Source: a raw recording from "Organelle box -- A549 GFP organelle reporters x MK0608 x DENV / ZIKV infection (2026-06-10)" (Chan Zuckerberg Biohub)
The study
Live A549 human lung adenocarcinoma cells carrying one GFP organelle marker and one mCherry virus reporter are imaged in 3D on a spinning-disk confocal, uninfected or infected with dengue or Zika virus, with the replication inhibitor MK-0608 or its solvent DMSO.

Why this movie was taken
It is one of many fields in a collection comparing organelles and reporters across infection and drug conditions; nobody chose it for what it shows. This field is from well C5: Zika virus with DMSO. Top left, GFP-TOMM20 (mitochondrial outer membrane), maximum projection that may miss part of the cell depth. Top right, label-free phase, one plane. Bottom left, mCherry pAL17, a ZIKV translocation sensor; by general knowledge, not the record, such sensors are anchored in the endoplasmic reticulum and designed to enter the nucleus when cut by viral protease. Bottom right, merge (GFP green, mCherry magenta). Four frames, at 0, 6, 12 and 18 h after the first; filming began a few hours after virus addition, dose not given. 0.352 µm per pixel. Gamma 0.7, fixed contrast; bright parts can saturate. No bleaching, drift or focus correction. Cells may move, divide or detach between frames.

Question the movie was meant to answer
Do the mitochondrial marker, the sensor's distribution and the cells' appearance change over 18 h in this well, and if so how and when?

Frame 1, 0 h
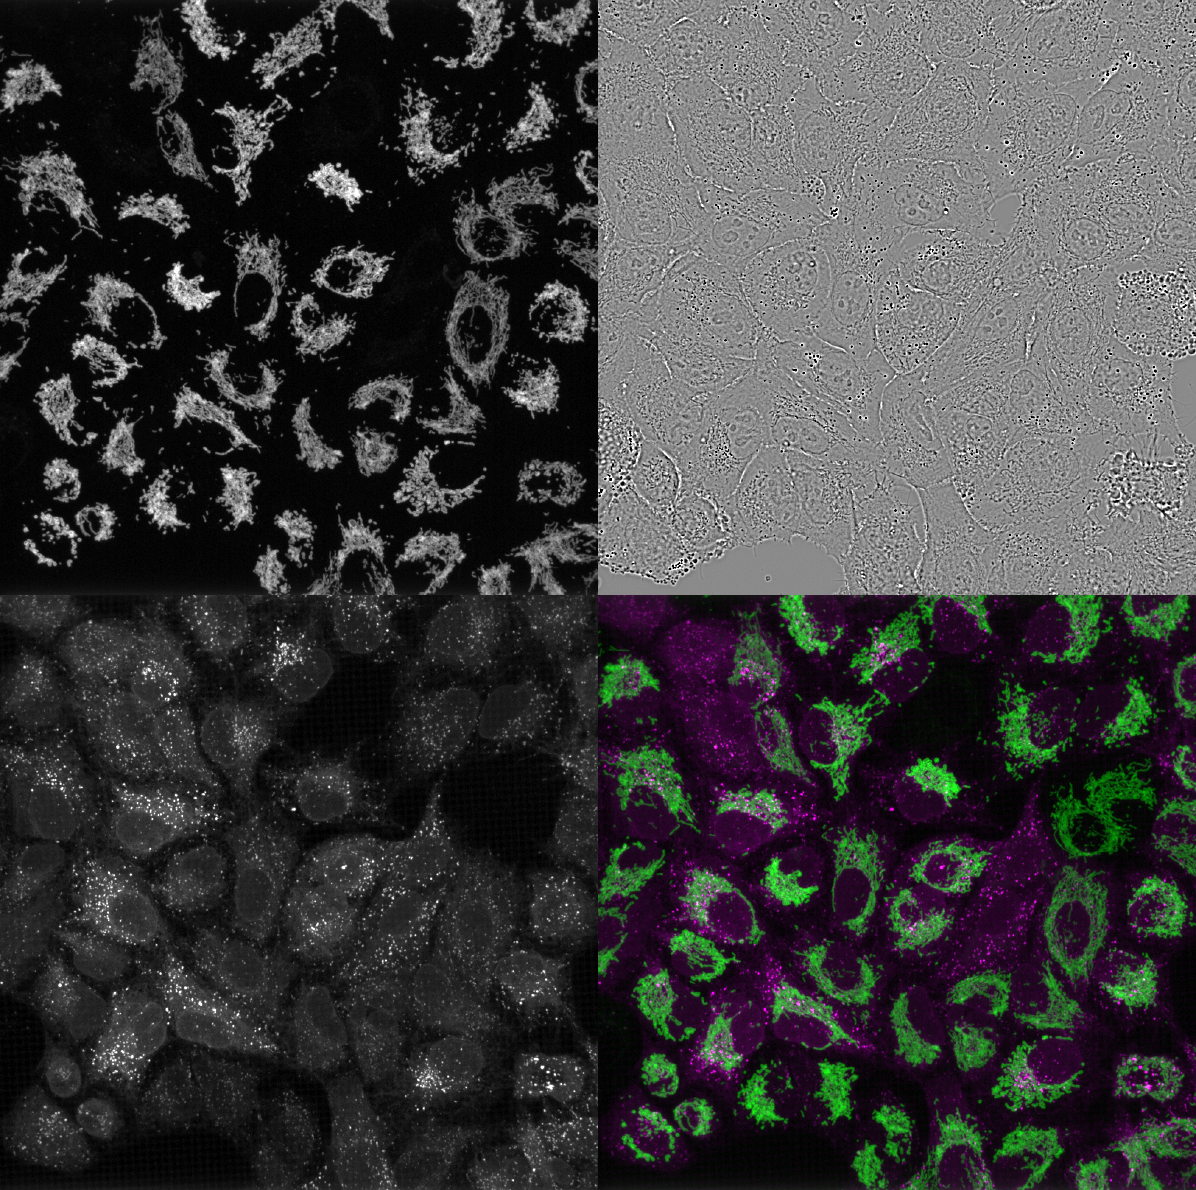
These are A549 lung epithelial cells in a nearly confluent sheet, a few hours into exposure to Zika virus with only the solvent DMSO, so replication is not blocked by drug. Zika RNA is translated and copied on ER membranes, and its NS2B-NS3 protease cuts viral and some host proteins there. The sensor is presumably held at the ER until that protease releases its mCherry to the nucleus, so nuclear filling would report infection cell by cell. GFP-TOMM20 shows whether mitochondria, which constantly fuse, divide and ride microtubules, are reorganised meanwhile.

Most cells are still spread, with clear nuclei and nucleoli in phase, though a few at the sheet's margins are already densely granular and may be stressed. Mitochondria gather beside or around the nucleus, often as a one-sided crescent; some cells keep long tubules, while others hold short pieces and compact clumps. This variety is the starting point, not evidence of infection. The sensor is faint in cytoplasm and nuclei, with bright cytoplasmic puncta, probably lysosomes or aggregates, since mCherry resists lysosomal breakdown. No nucleus stands far above its cytoplasm, so widespread cleavage is not evident. Some cells carry only one reporter, so a missing signal need not reflect the virus.

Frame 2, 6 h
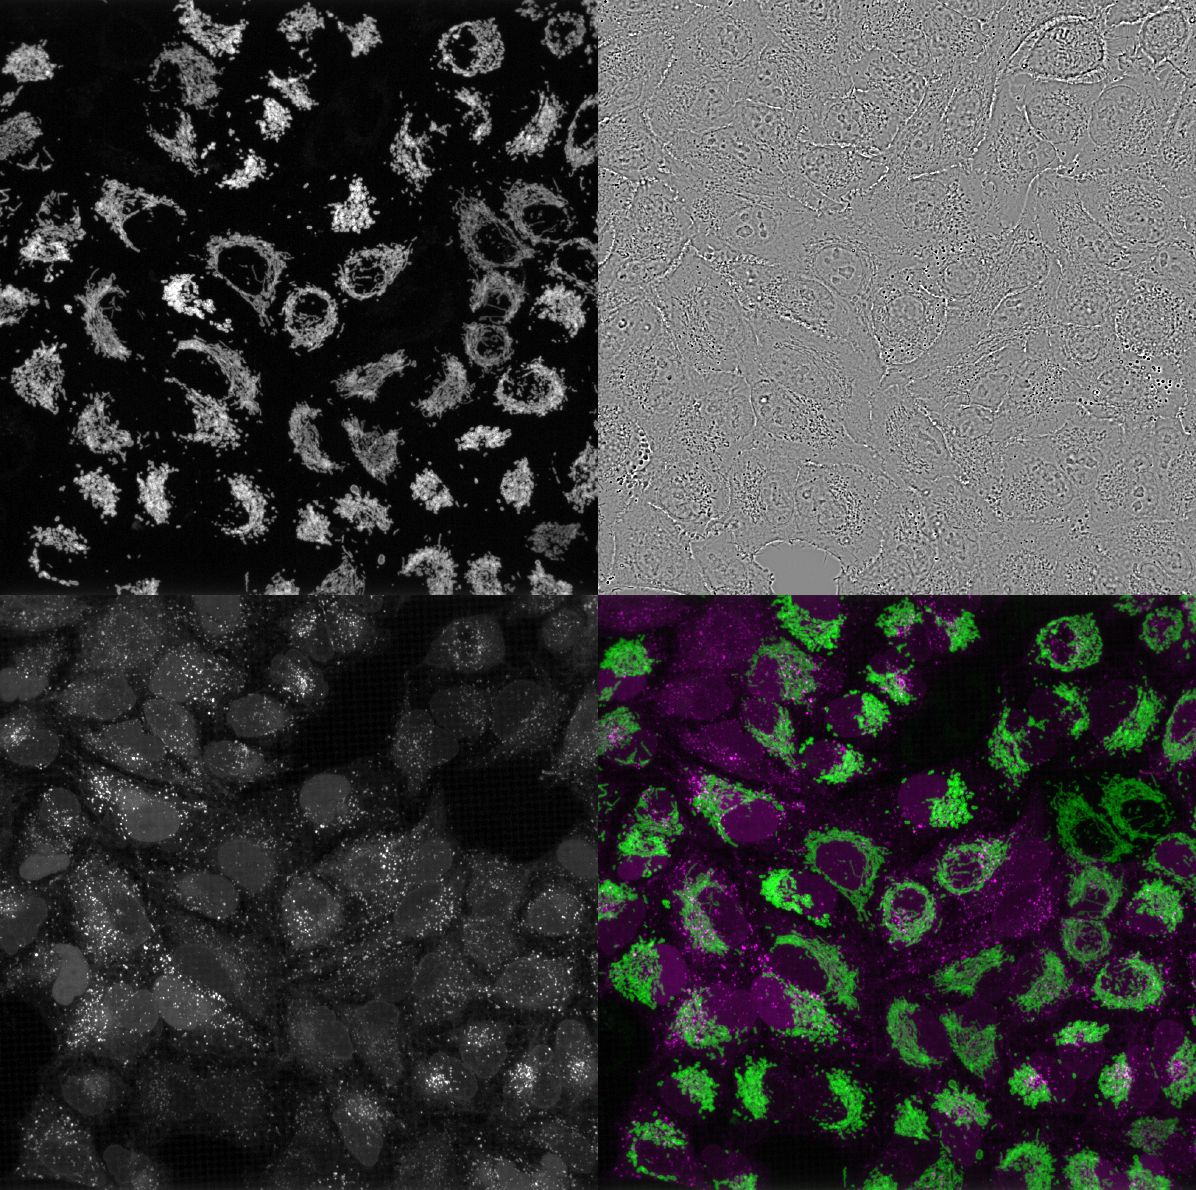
Zika protease has probably become active in a first set of cells over these six hours. About a dozen nuclei, more of them in the left half of the sheet, now hold smooth mCherry clearly above their own cytoplasm, whereas at 0 h almost none stood out; uninfected DMSO fields show no such filling at this time. This fits release of mCherry from the ER sensor, and so translation of viral polyprotein. Filling is uneven, as expected if cells were infected at different times or doses, or express different amounts of sensor. The cytoplasmic puncta persist almost unchanged.

Mitochondria have begun to shorten in some cells, with more rods and beads, which suggests a slight tilt toward fission. The change is modest: a few small rings of TOMM20 outer membrane were already present at 0 h, and many cells keep tubules. Two uninfected fields show no net shortening over the same interval, but that is too few to assign the change to the virus.

Most cells stay spread and cover most of the earlier gaps. Near the upper right one cell has contracted, with bar-like dense material at its centre and mitochondria and diffuse sensor pushed aside, so it is probably in early mitosis. One large tubule-rich cell is replaced by two smaller ones side by side, probably its daughters.

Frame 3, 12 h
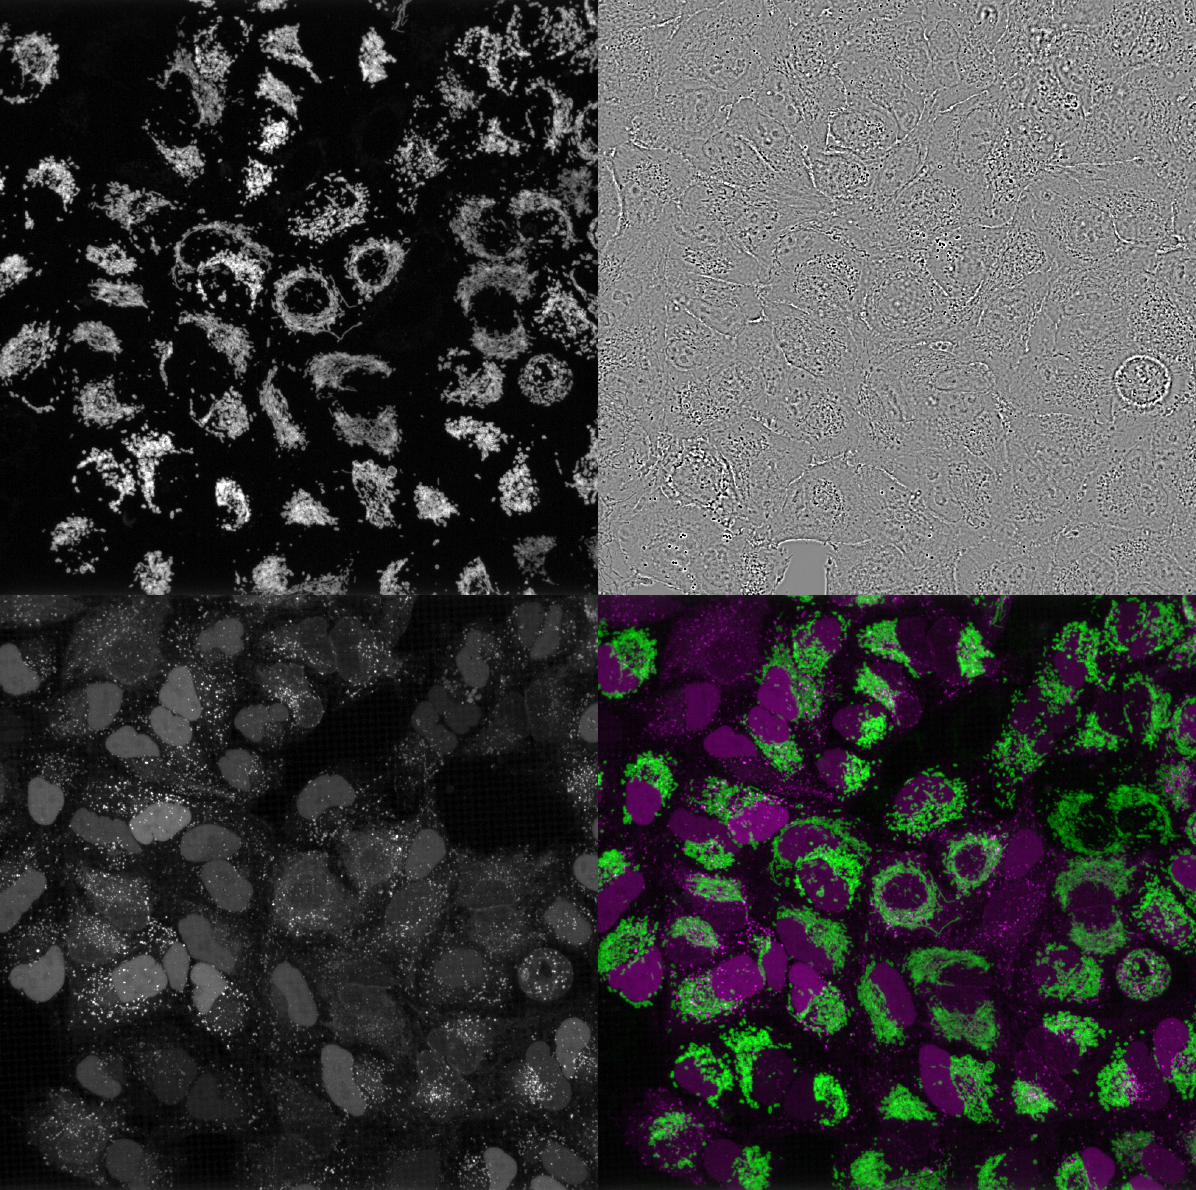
Viral protease activity has probably risen and spread through the sheet. About thirty nuclei, roughly three times as many as at 6 h, now carry strong, smooth mCherry above a dim cytoplasm, still more of them on the left but now also in the lower and right parts. That contrast favours relocation of cleaved sensor over simply higher expression, and uninfected DMSO fields show almost none. Some sensor-positive cells still show no nuclear excess, so they are probably uninfected or at an earlier stage. The puncta remain, but their total signal has dropped by about a quarter.

Filled nuclei are also changing shape. Several are notched or kidney-shaped, and near the upper right, beside granular material in phase, cells that held oval nuclei or were contracted at 6 h now hold lobed or multiple nuclei. One cluster lies where the probable mitotic cell was, so failed division is a possible cause.

Mitochondria have shortened further, with many cells holding separate beads and small rings. This implies that fission outpaces fusion, perhaps with swelling; uninfected fields show no net shortening by this time. The link to infection is still loose within the field: two cells with ring-like networks around unfilled nuclei keep tubules, but so do a few with filled nuclei.

Most cells remain attached, so cell death is not widespread. One cell on the right has rounded up into a sphere, with mitochondria and sensor throughout except for a small central zone. That fits condensed chromosomes after nuclear envelope breakdown, so it is probably in mitosis.

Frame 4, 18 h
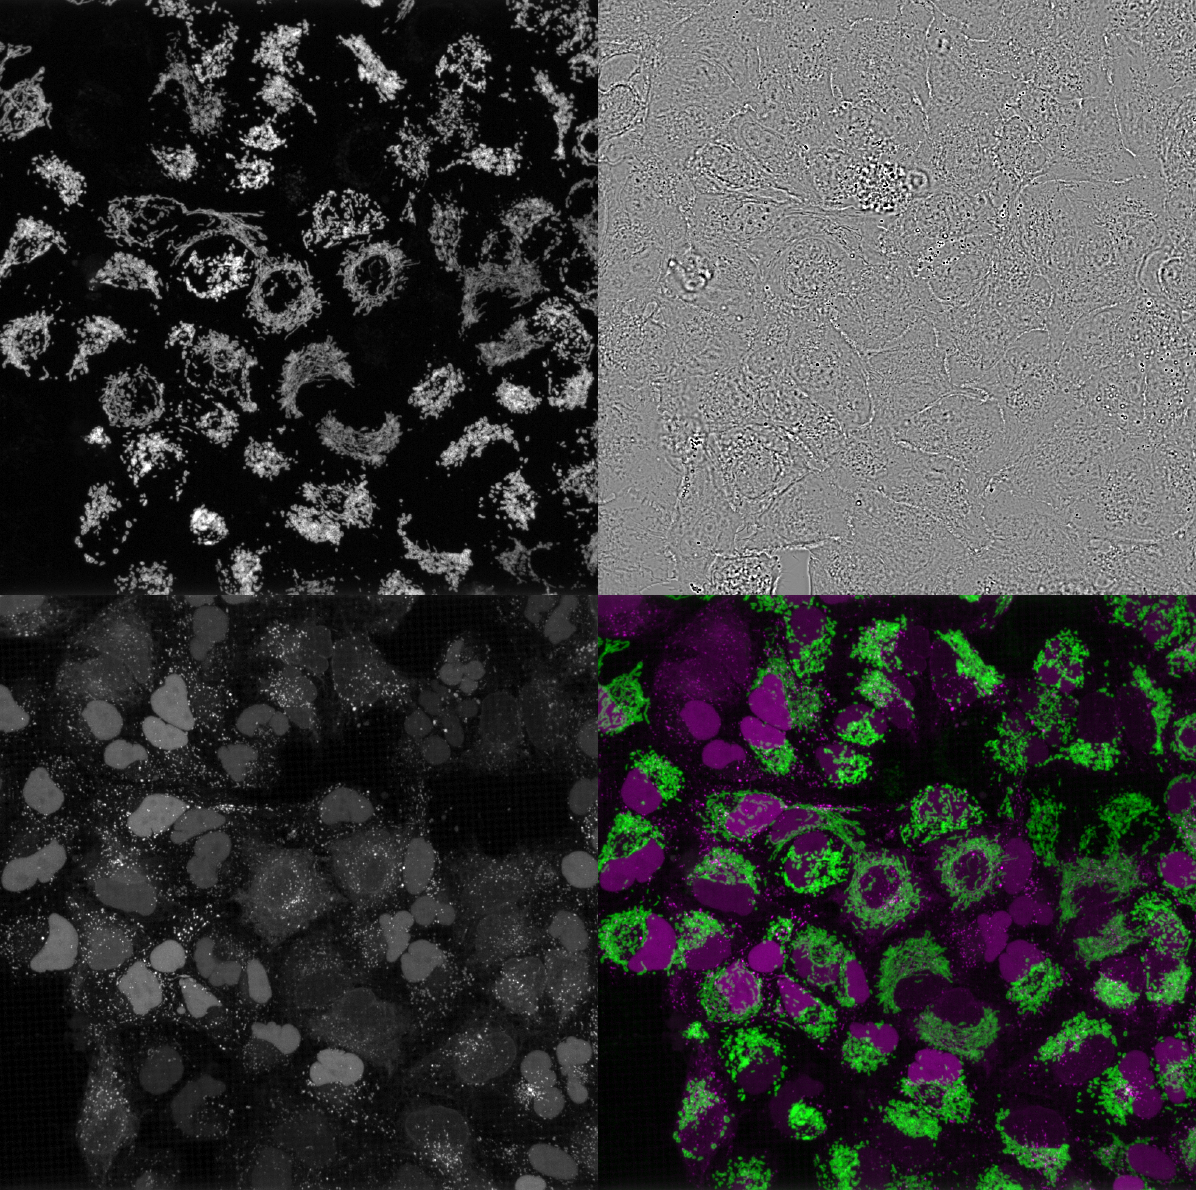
Zika protease activity appears sustained, with a smaller further rise than in the previous interval. Most nuclei filled at 12 h still hold strong mCherry, and several more have joined them, mainly in the right half, including a group just right of centre. Part of the rise in separate filled bodies comes from nuclei that have split into more lobes. Sensor puncta have faded to about half their starting signal, while in uninfected DMSO fields they change little, so bleaching alone is an unlikely cause; infected cells may be supplying less uncut sensor.

The nuclear notches and lobes persist and become more common, and the upper-right cells now show clusters of small, rounded nuclear profiles. In other cells, Zika replication factories sit along the edge of the nucleus [PMC5915449], so they could press on it here, and abnormal mitosis can also leave lobed nuclei in infected cells [PMC9093132]; nothing in this movie separates these.

Mitochondria hold at the 12 h state, with many beads and small rings but no clear further shortening. The two ring-network cells and a neighbouring crescent-shaped pair keep tubules around nuclei without clear mCherry excess, yet at least two cells with filled nuclei also keep them. Cleavage therefore does not by itself predict fragmentation.

Local damage is increasing, with new dense granular or refractile remnants in phase, but the sheet stays attached. In place of the rounded cell on the right lie two adjoining cells, each with a compact mitochondrial mass and an unfilled nucleus, so it probably completed division.

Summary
Zika virus translates its polyprotein at the ER, where its protease also cuts host proteins. The sensor is presumably ER-anchored until that protease frees mCherry to enter the nucleus, so nuclear filling serves as a cell-by-cell clock of viral protein production. At 0 h, almost no nucleus stood out from its cytoplasm. By 6 h about a dozen were clearly filled, more on the left; by 12 h about thirty, while the cytoplasm stayed dim, which fits relocation of cleaved sensor. By 18 h there were about forty filled bodies, some of them lobes of one nucleus, with most additions on the right. Notched and lobed nuclei were already present at 12 h and more common at 18 h.

Meanwhile, mitochondria shifted modestly from a mix of tubules and clumps toward rods, beads and small rings, slightly at 6 h, most by 12 h and no further by 18 h, which implies that fission outpaced fusion. Some cells kept tubules throughout. The sheet closed most of its gaps and stayed largely attached. Some cells probably divided, including one rounded at 12 h and replaced by two adjoining cells at 18 h. Granular or refractile damage stayed local.

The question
Yes for the sensor, and more weakly for mitochondria. Nuclear filling starts between 0 and 6 h, rises most between 6 and 12 h and grows more slowly to 18 h. Another field of this well follows the same course. Two uninfected DMSO fields show almost no filled nuclei over 18 h, so the filling depends on infection rather than light or crowding. Two infected fields with MK-0608 fill late, with a handful of nuclei at 12 h and about 20 to 25 at 18 h, so the drug appears to delay rather than abolish the signal.

Mitochondrial length per free end fell by about 16% by 12 h here and 13% in the other field, but not in the uninfected fields, which suggests a link to infection. Other work reports fragmentation in Zika-infected neural cells, though elongation was seen in liver cells [PMC7785723]. Cell appearance changes in nuclear shape and local damage, without widespread detachment. Each condition is one well, fields are not independent replicates, and six-hour gaps hide exact onsets and many fates.

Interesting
Tubular mitochondria persist in the two ring-network cells and the crescent-shaped pair, whose nuclei lack clear mCherry excess at 12–18 h. They may be uninfected, but at least two filled cells also keep tubules, so confidence in a single-cell link is low. Measuring mitochondrial length against nuclear-to-cytoplasmic mCherry in each cell, across replicate wells, would test it.

Near the upper right, nuclei that were oval or in a probable mitosis at 6 h are lobed or multiple by 12 h and clusters of small profiles by 18 h. Zika factories along the nuclear edge [PMC5915449] could press on nuclei, or division may have failed, as in infected neural progenitors, where lobed nuclei were more frequent and severe than in several other lines tested [PMC9093132]. The shape change is clear, its cause uncertain. Staining for NS3, DNA and lamin, plus faster imaging, would separate these.

Bright sensor puncta lose about half their total signal by 18 h, here and in the other field of this well, but change little in uninfected fields and by no more than a fifth with MK-0608. Bleaching is therefore unlikely to be the main cause. Reduced supply of uncut sensor as protease acts, or lysosomal turnover, is more likely; LAMP1 labelling and a non-cleavable sensor would help.

